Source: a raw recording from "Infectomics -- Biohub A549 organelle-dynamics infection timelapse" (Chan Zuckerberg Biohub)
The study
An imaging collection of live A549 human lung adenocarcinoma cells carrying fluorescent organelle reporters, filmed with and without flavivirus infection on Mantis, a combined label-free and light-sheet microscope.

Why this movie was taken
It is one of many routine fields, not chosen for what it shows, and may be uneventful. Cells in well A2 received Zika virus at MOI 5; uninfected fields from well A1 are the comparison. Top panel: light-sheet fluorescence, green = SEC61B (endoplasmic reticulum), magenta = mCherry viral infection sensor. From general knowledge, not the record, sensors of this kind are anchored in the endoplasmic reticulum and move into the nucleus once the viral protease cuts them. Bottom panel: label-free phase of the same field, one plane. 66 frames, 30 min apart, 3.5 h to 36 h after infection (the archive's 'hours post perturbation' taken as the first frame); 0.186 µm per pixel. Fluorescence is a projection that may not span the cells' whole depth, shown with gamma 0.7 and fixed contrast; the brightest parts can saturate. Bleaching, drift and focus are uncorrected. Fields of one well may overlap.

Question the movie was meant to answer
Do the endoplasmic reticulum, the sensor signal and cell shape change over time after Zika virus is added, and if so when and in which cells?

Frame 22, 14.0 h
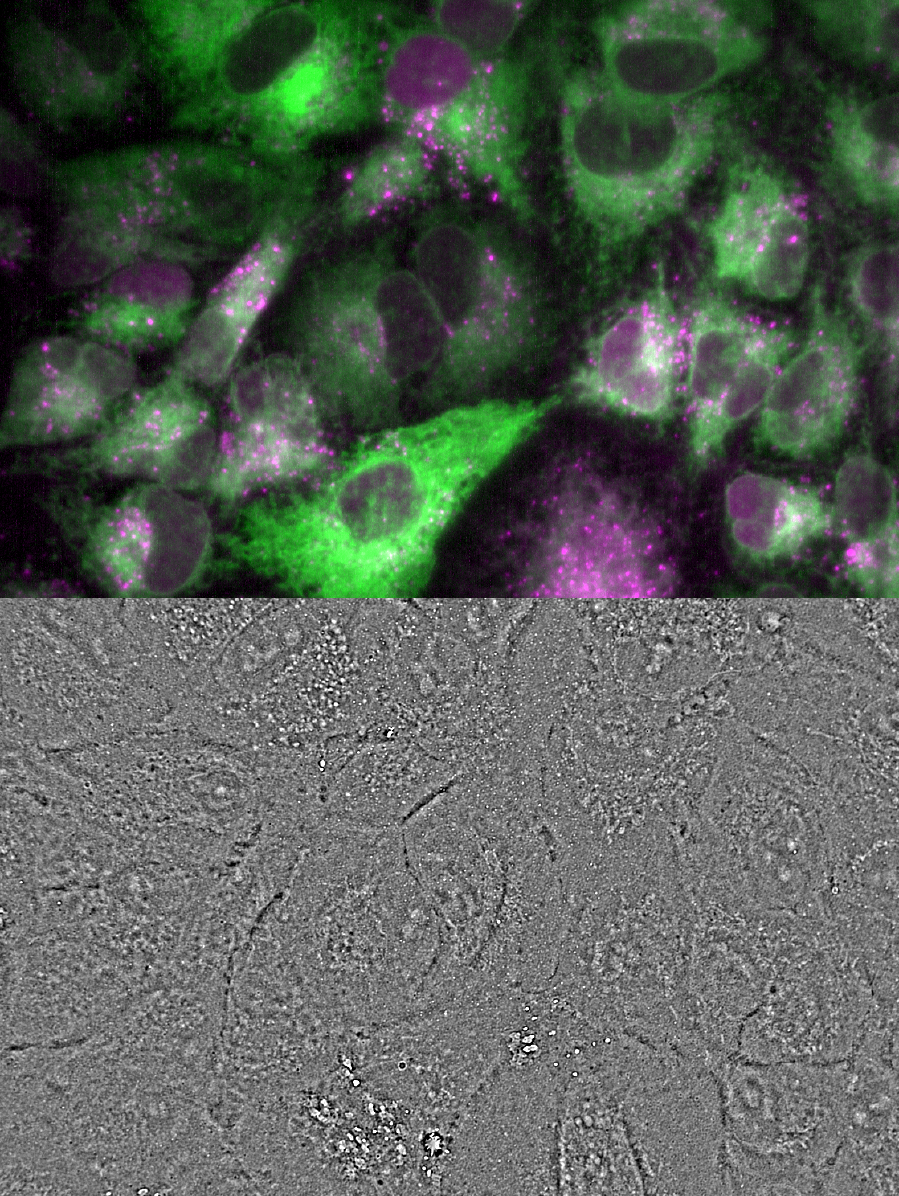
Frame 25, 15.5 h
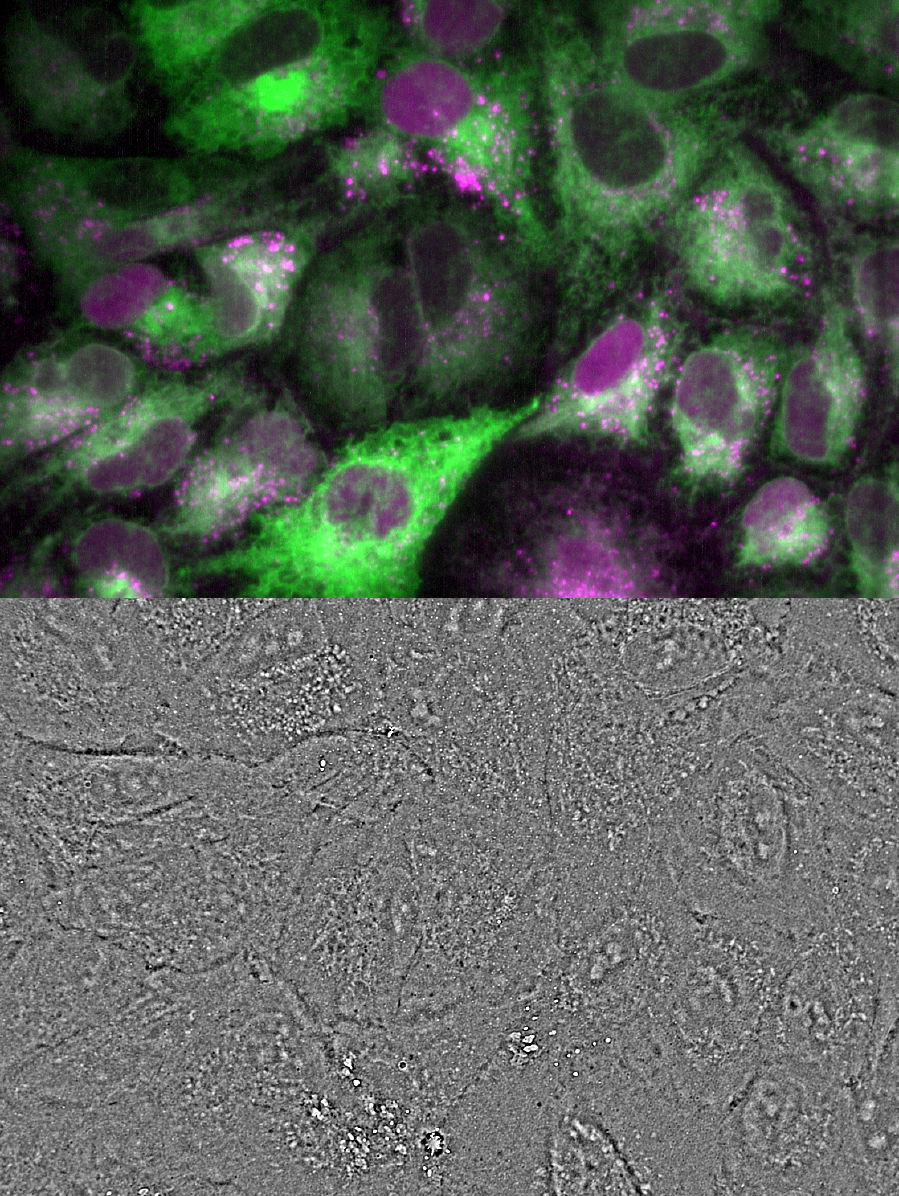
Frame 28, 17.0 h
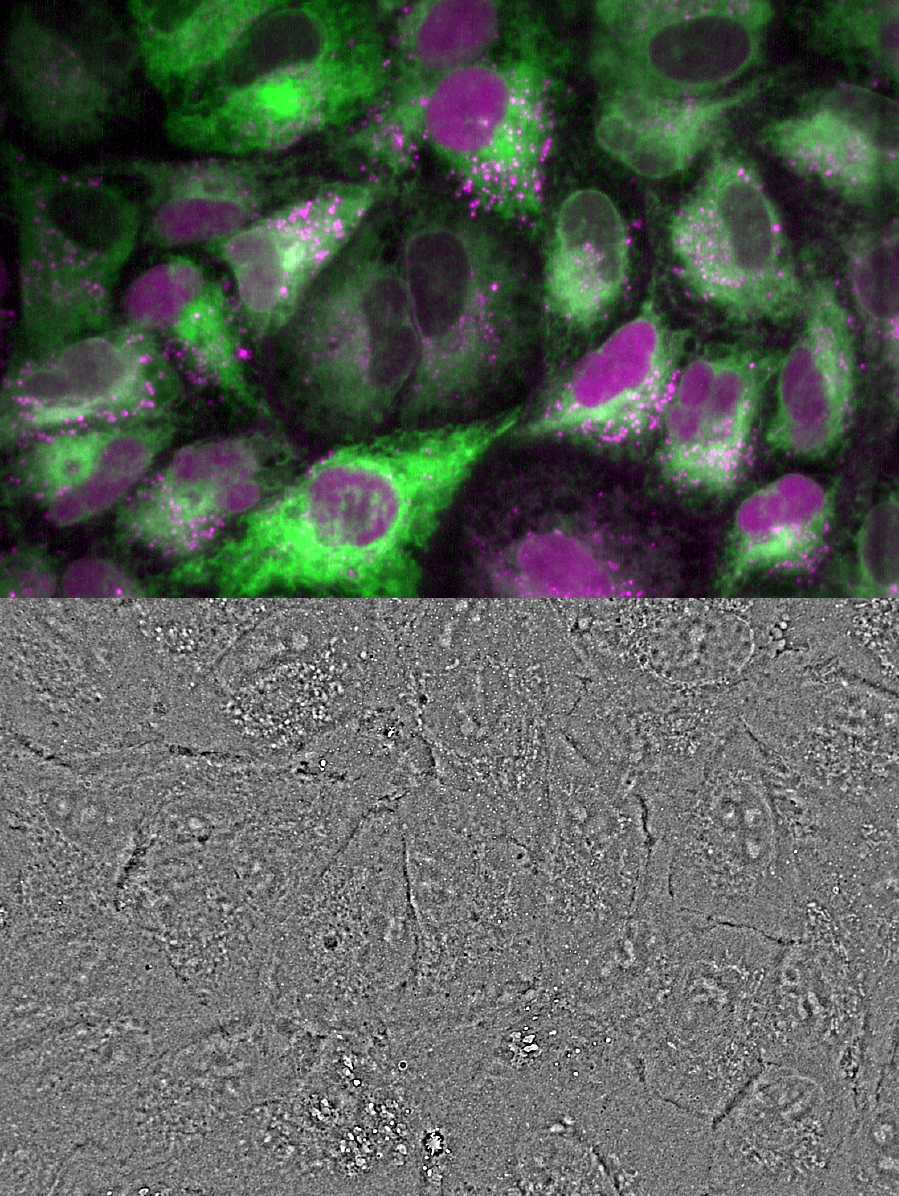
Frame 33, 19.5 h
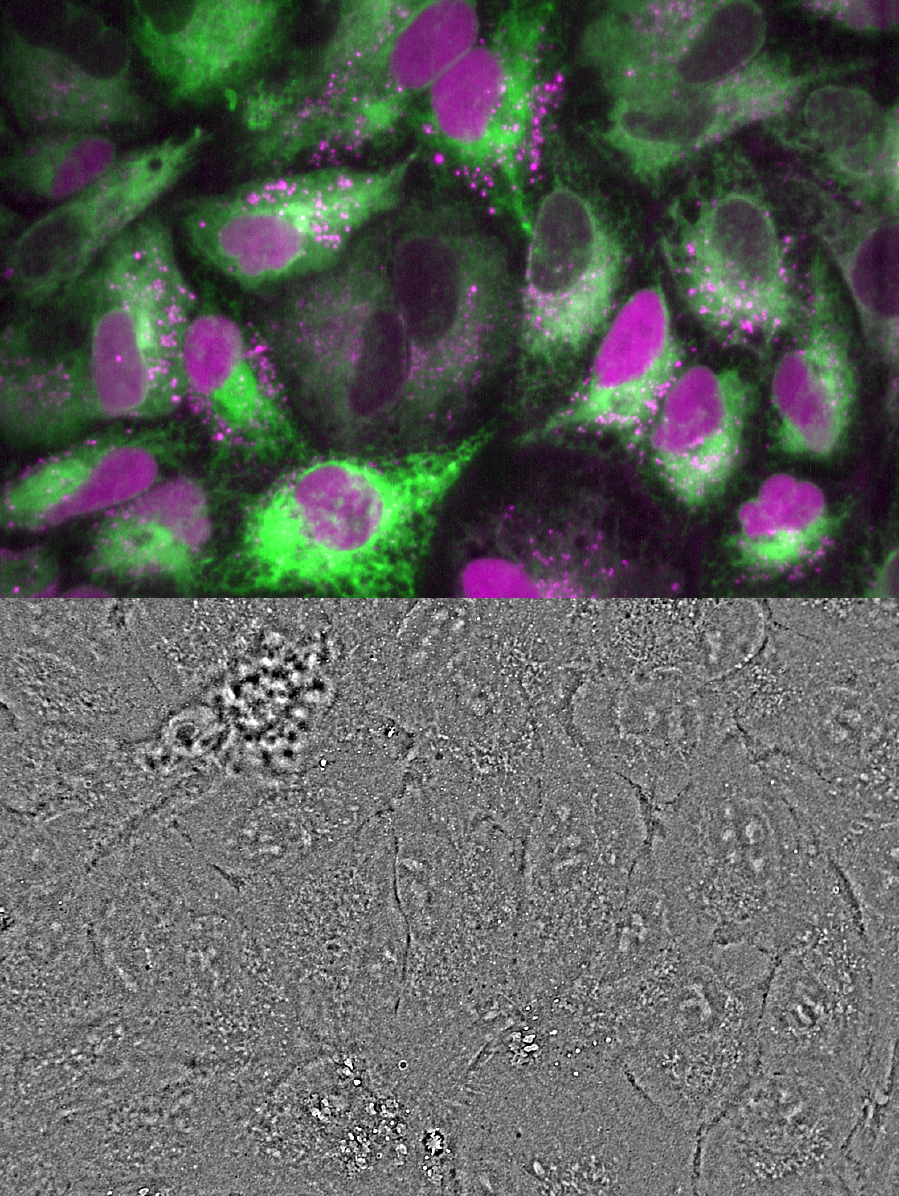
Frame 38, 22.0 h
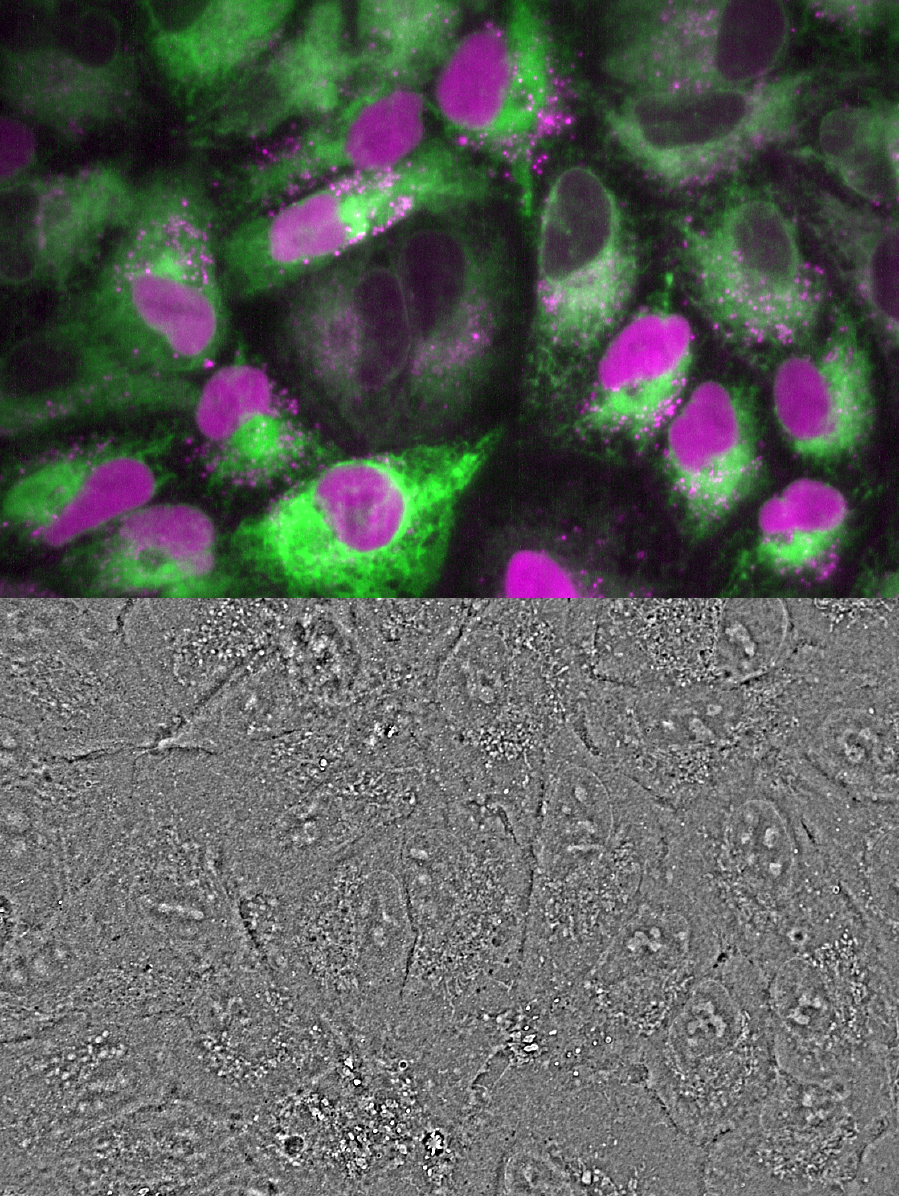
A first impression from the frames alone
The order of sensor entry and ER condensation seems to differ between early- and late-positive cells. Frames: in the cell left of the central pair, nuclear sensor rises from about 18 h and a compact SEC61B ball forms at 20-21 h. In the brightest cell the nucleus is clearly positive by about 15.5 h, but a defined mass appears only at 20-23.5 h. In the late cells the order looks simultaneous or reversed. The cell right of centre already has a bright SEC61B patch at one end of a still faint nucleus at 28.5-29.5 h, and the upper-left cell gathers ER at 33-34 h before its nucleus is clear at 35-36 h. Knowledge: cleavage reports protease activity, whereas ER condensation probably reflects accumulated viral membrane proteins. Inference: late cells may follow a faster or different course (for example more incoming virus from neighbours), or their weak sensor crosses the visible threshold late.

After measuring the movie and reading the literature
Infection signal and ER clumping: no order switch
In 18 Zika-infected cells the endoplasmic reticulum clumped within hours of the infection sensor starting to enter the nucleus, and with only three late-turning cells, which disagreed with one another, there is no sign that late cells follow a different order.

The claim needs late-positive cells to reverse the order of sensor entry and endoplasmic reticulum (ER) compaction. The decisive test, many late cells in independent wells with NS3 and dsRNA staining, cannot be run here: only three late cells could be scored, all in one movie. The tests that could be run did not support it.

Both events are real. Nuclear mCherry rises over hours and SEC61B gathers into a compact mass beside the nucleus in 4 of 4 infected movies. Nuclear filling was seen in 0 of 2 uninfected movies and a new mass in 0 of 6 scored uninfected cells.

I tracked nuclei and dated ER compaction twice from green-only crops with hidden identity and time; blinding was partial. The passes agree within 1 h in 14 of 18 cells. Of the reader's four cells, the brightest shows the stated long lag (ER 20.5 h, nucleus starting 12.25 h), though its SEC61B was partly clipped. The other early cell has a compact patch at 17.5-18.5 h, as its nucleus starts to rise (17.75 h), so it does not fit. The late cell right of centre is near simultaneous. The late upper-left cell does gather ER before its nucleus is obvious, as reported, but not before its fitted start (29.25 h against 30-30.5 h). A third late cell, upper right, is nucleus-first by about 5 h, against the claim.

Across 18 cells, ER follows the start of nuclear rise by 1 h or more in 14-16 and leads by 1 h or more in none. Against the 2x landmark, the only level no uninfected track reached, 7 of 16 cells are ER-first and 7 nucleus-first. The landmark therefore largely decides the apparent order. Late and early groups do not differ under any dating (p at least 0.41). Lag does shrink with later nuclear onset (p 0.014-0.05), as the claim predicts, but shuffling ER times in early cells reproduces this.

Measurements against my reading: late hinge lags have a shorter median (1.75 versus 3.25 h); the automatic ER index agrees poorly with blinded dates; low nuclear thresholds fire in uninfected tracks. The projection may not span the cell, so a mass over or under a nucleus could be missed.

Seen: the two events and their dates. Inferred: dim late nuclei are dated late by eye. Untested: why lags vary.

The nearest paper, PMC9640912, already shows nuclear reporter and perinuclear ER intensity rising together in dengue-infected cells; PMC10754076 shows Zika gathering ER beside the nucleus from 16 h. What is left is a per-cell lag spread in 18 cells of one well.

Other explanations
1. Late cells really follow another order or a faster course. FOR: M4; shorter median late hinge lag; the negative correlation. AGAINST: M12 (1 of 3 late cells) goes clearly nucleus-first with a 5.25 h lag; early M1, M6 and M13 have hinge lags of at most 2 h, like the supposed late pattern; p at least 0.41 throughout, with n=3. Likelihood about 0.10.
2. Constant biological lag, all scatter from measurement. FOR: strong criterion dependence, clipped SEC61B in M2, hinge errors not estimated. AGAINST: blinded ER dates repeat (rho 0.79 in early cells), hinge lag spans about 0 to 8 h, and ER and nuclear dates are uncorrelated among early cells (rho -0.05 by hinge, -0.20 on repeat). Lack of correlation is also what noisy dates over a narrow range would give. Likelihood about 0.15.
3. Ordinary juxtanuclear ER. One uninfected cell (other8_e) has a persistent bright zone, and the automatic ratio overlaps controls (95th percentile 3.64). AGAINST: 0 of 6 control cells formed a new compact mass. It may make some early ER dates too early, not the late masses.
4. Neighbour overlap in M4: a dying neighbour's fading magenta nucleus lies against it at about 29-34 h, which could mislead the eye or the weak nuclear trace.
5. Projection: one projected image that may not span the cell depth can hide a mass above or below the nucleus or change its apparent start as a cell rounds or turns. No z-stack is available, so this cannot be excluded for any single cell, M2 and M3 especially.

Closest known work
Nearest: PMC9640912 (opened). Live U2OS cells with a protease-released nuclear reporter and an ER marker, DENV: nuclear entry from about 8 h, 50% at about 14 h; nuclear signal correlates with perinuclear ER intensity over time (14 infected cells). Same paired readouts in single cells; different virus, cells and lumenal ER marker; no per-cell lag or order in the passages read.
PMC10754076 (opened): ZIKV gathers ER into perinuclear main replication compartments from 16 hpi, in step with viral RNA; >80% of infected cells at 32 hpi. Same structure and similar timing; no protease sensor in the passages read.
PMC5850402 (opened): A549 ZIKV protease reporter, nuclear entry first at 8-9.5 h, matching NS3. Same cells and virus; no ER marker in the passages read.
PMC7708840, PMC7600424 (abstracts only): ZIKV dense tubular ER matrices; same reporter design for coxsackievirus B.
Left as new: at most a per-cell lag distribution in 18 cells of one well.

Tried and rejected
DoG condensation index: picked nuclear rims and neighbours. Tracked-patch ratio: overlaps controls and agrees poorly with blinded scores; reported only as a third dating. Absolute threshold 0.3: fails for cells starting bright (M7) or staying dim (M4, M12). Relative 1.3x and 1.5x: fire in 10 and 5 of 13 uninfected tracks, so not used for order. 2x: fires in 0 of 13 controls but misses M4 and M7. Lag-onset correlation: reproduced by shuffling. My first wording, that order reverses from cell to cell, was withdrawn: by hinge fit no cell reverses. Lag versus SEC61B level (rho 0.26-0.29, p at least 0.24) and baseline nuclear signal (rho -0.27 to -0.40, p at least 0.10): not shown. Out-of-focus main frame 45 and empty control frame 4 (001000) were excluded; an out-of-focus control frame was not. Blinding was partial, since I had seen the movies.

